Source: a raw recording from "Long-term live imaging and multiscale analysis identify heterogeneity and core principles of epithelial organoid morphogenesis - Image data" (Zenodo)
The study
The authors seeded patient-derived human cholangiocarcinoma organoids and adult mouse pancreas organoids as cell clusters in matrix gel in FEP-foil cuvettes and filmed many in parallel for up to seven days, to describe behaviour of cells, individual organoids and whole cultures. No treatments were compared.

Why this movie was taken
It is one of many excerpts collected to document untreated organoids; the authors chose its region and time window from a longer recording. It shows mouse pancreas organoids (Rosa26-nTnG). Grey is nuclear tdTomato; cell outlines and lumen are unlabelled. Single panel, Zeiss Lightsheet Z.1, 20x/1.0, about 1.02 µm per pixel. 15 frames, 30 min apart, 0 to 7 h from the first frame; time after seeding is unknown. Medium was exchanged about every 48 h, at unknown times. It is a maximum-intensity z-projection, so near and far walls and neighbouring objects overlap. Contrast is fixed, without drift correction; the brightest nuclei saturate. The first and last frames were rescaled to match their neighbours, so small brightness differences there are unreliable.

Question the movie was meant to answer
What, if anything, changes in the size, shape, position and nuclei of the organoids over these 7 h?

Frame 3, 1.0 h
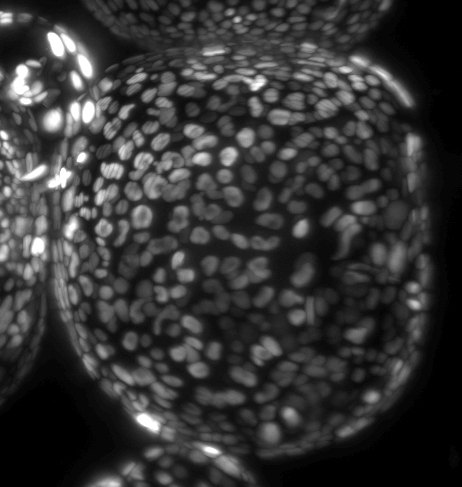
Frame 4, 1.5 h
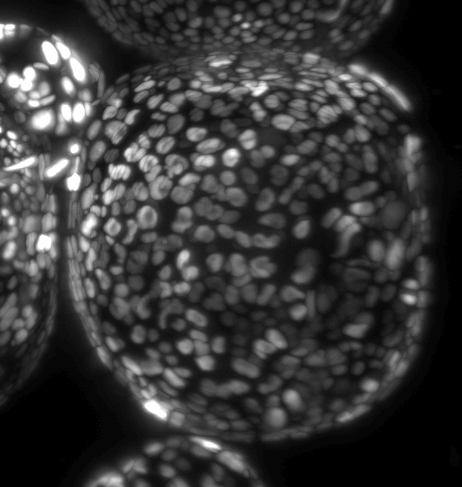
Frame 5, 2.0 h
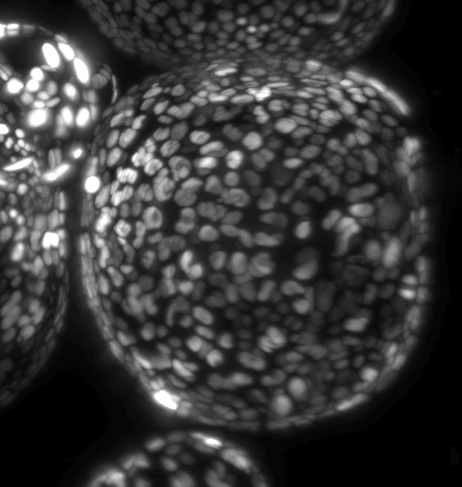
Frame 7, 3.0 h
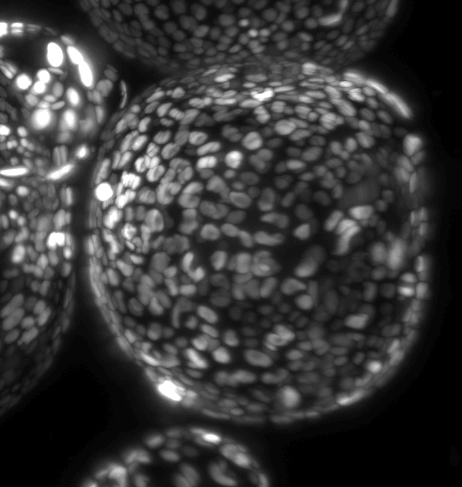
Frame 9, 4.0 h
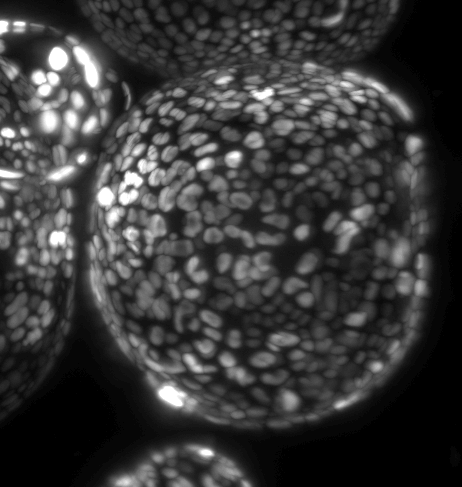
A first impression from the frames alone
A group of brightening nuclei becomes a ring around a small dark centre as deflation reverses. Seen: a few wall nuclei brighten from about 1.0 h. At 3.5 h they form a saturated clump. From 4.0 h they stand around a small nucleus-free centre, which is clearest at 5.0-7.0 h. The ring keeps its form and stays saturated while the wall spreads again. Known from other epithelia: cells form rosettes around extruding cells and closing wounds. Inference: this may be a wound-closure or extrusion rosette, possibly marking the site that leaked and resealed, because the dark centre first becomes clear in the half hour when the cyst starts to refill. The earlier notes record the brightening but not the ring. A chance overlap of near- and far-wall nuclei remains possible.

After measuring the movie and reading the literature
Bright "ring" is old neighbours packed closer
In one shrinking mouse pancreas organoid, three neighbouring bright nuclear shapes that were already grouped at the start moved closer and brightened until they looked like a ring, and nothing seen shows that the ring is a healing wound or a leak.

The tests that would decide this finding, depth in the z-stack, a junction or actin label and a luminal tracer, cannot be run on this movie. There is one ring in one cyst.

The ring-like figure is there. One free-edge ray shows the cyst shrinking from 194 to 149 px by 3.5 h and recovering to about 180 px. A closed dark spot surrounded by bright nuclei is present in 8 of 8 frames from 3.5 h. But 3 of 3 of its objects, an upper striped one, a small left one and a two-lobed lower one, already stand around the same open gap at 0 h. The upper-lower edge gap then falls from 6-7 to 2 px during deflation. No nucleus is seen arriving at, or leaving, the centre. The coincidence with the turn to refilling is what packing also predicts.

The brightening is real but not unique. The upper object rises 1.44-fold and the lower 1.52-fold by 4 h; 44 and 35 of 186 tracks, respectively, rise at least as much, most of them over 100 px away. Saturation, reaching 80% of the upper disk, hides the true rank and makes the centre look emptier than it is.

Several measurements go against plain packing. The pair approached more than most: only 8 of 97 neighbour pairs came as close in proportion. It then spread back little (ratio 1.04; 29 of 97 as low), and ended at 0.74 of its first distance (12 of 97 as low). The edge gap narrowed to 1 px while the cyst refilled, and the upper object grew without clear dimming. At fixed level the hole widened from 31 to 63 px, then narrowed to 41, so I withdraw my earlier statement that it doubles. The pairs are noisy and the ring was picked after the fact.

Maximum projection could itself have produced the figure, by overlapping near and far walls or a second nucleus. Stable arrangement and common striping favour one tilted wall, as inference only. Excerpting limits us to one collapse.

None of three other movies showed a matching ring in sampled frames. Only mPO_08 clearly deflates and recovers, and there a loose arc of bright small nuclei appears afterwards. That is a lead against me, not a repeat of the ring.

The nearest opened paper, the source PMC7903752, reports collapse and re-expansion and models rupture. PMC12807866 shows induced leakage collapsing the lumen. Neither showed a ring in the passages read. What is left is an unexplained bright, lasting contact between a few nuclei. Packing with projection and saturation is most likely (about 75%); a resealing leak about 6%.

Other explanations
1. Leak-site or wound-closure rosette (about 6%). For: timing; tight, lasting contact and late hole narrowing; a bright patch after deflation in mPO_08. Against: the group pre-exists, has about 3 objects, and no hole in the wall or debris is seen. Needs dextran, actin or ZO-1: cannot be run.
2. Extrusion rosette (about 4%). For: a saturated sphere lies beside it from f5. Against: the sphere is outside the ring, and no condensed nucleus passes through the centre. A low, dim central object is not excluded.
3. Near/far-wall overlap as the main cause (about 8%). For: maximum projection. Against: stable arrangement for 7 h and similar striping, though both walls could stripe alike. Needs the z-stack: cannot be run.
4. Local tilt, depth or illumination change, or another nucleus overlapping A late (about 7% as the main cause; may contribute). For: A's late area increase and widespread brightening. Not separable here.

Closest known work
Nearest opened: PMC7903752 (passages), the same dataset. Same: collapse and re-expansion of pancreas cysts. Differs: no ring or leak site in passages read.
PMC12807866 (opened, passages): same idea that a leaky epithelium drives lumen collapse in pancreatic organoids, tested with dextran and claudin disruption. Differs: induced leak; no ring in passages read.
PMC5735930 (not opened, abstract only): purse-string and crawling closure of wounds in Clytia; no wound is shown here.
PMC10066035 (not opened, abstract only): extrusion of infected cells from colon organoids; no expelled cell is seen here.
Left as new: only one unexplained bright, lasting contact among about three nuclear objects, with no mechanism shown.

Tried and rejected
Withdrawn: my earlier claim that the hole doubles on refilling. At fixed level it goes 31 to 63 to 41 px. Also withdrawn: that A-C's lasting contact is unremarkable; it is in the lower part of the pair distribution.
Dark-basin search: finds the target in f12-15, but gives 5-15 hits per main frame and 0-25 per other-movie frame (rim/centre >=2), many being ordinary gaps or borders. It does not show that equal rings are common.
A check: rays other than 40 deg were not used, being often caught by neighbours or the start limit; the f7 basin value is for an open gap. Optical-flow tracks gave B and C the same peak, so B was dropped. A check inscribed radius is a crude size and mixes in neighbours.
Could not be run: z-depth, actin/ZO-1, luminal tracer.

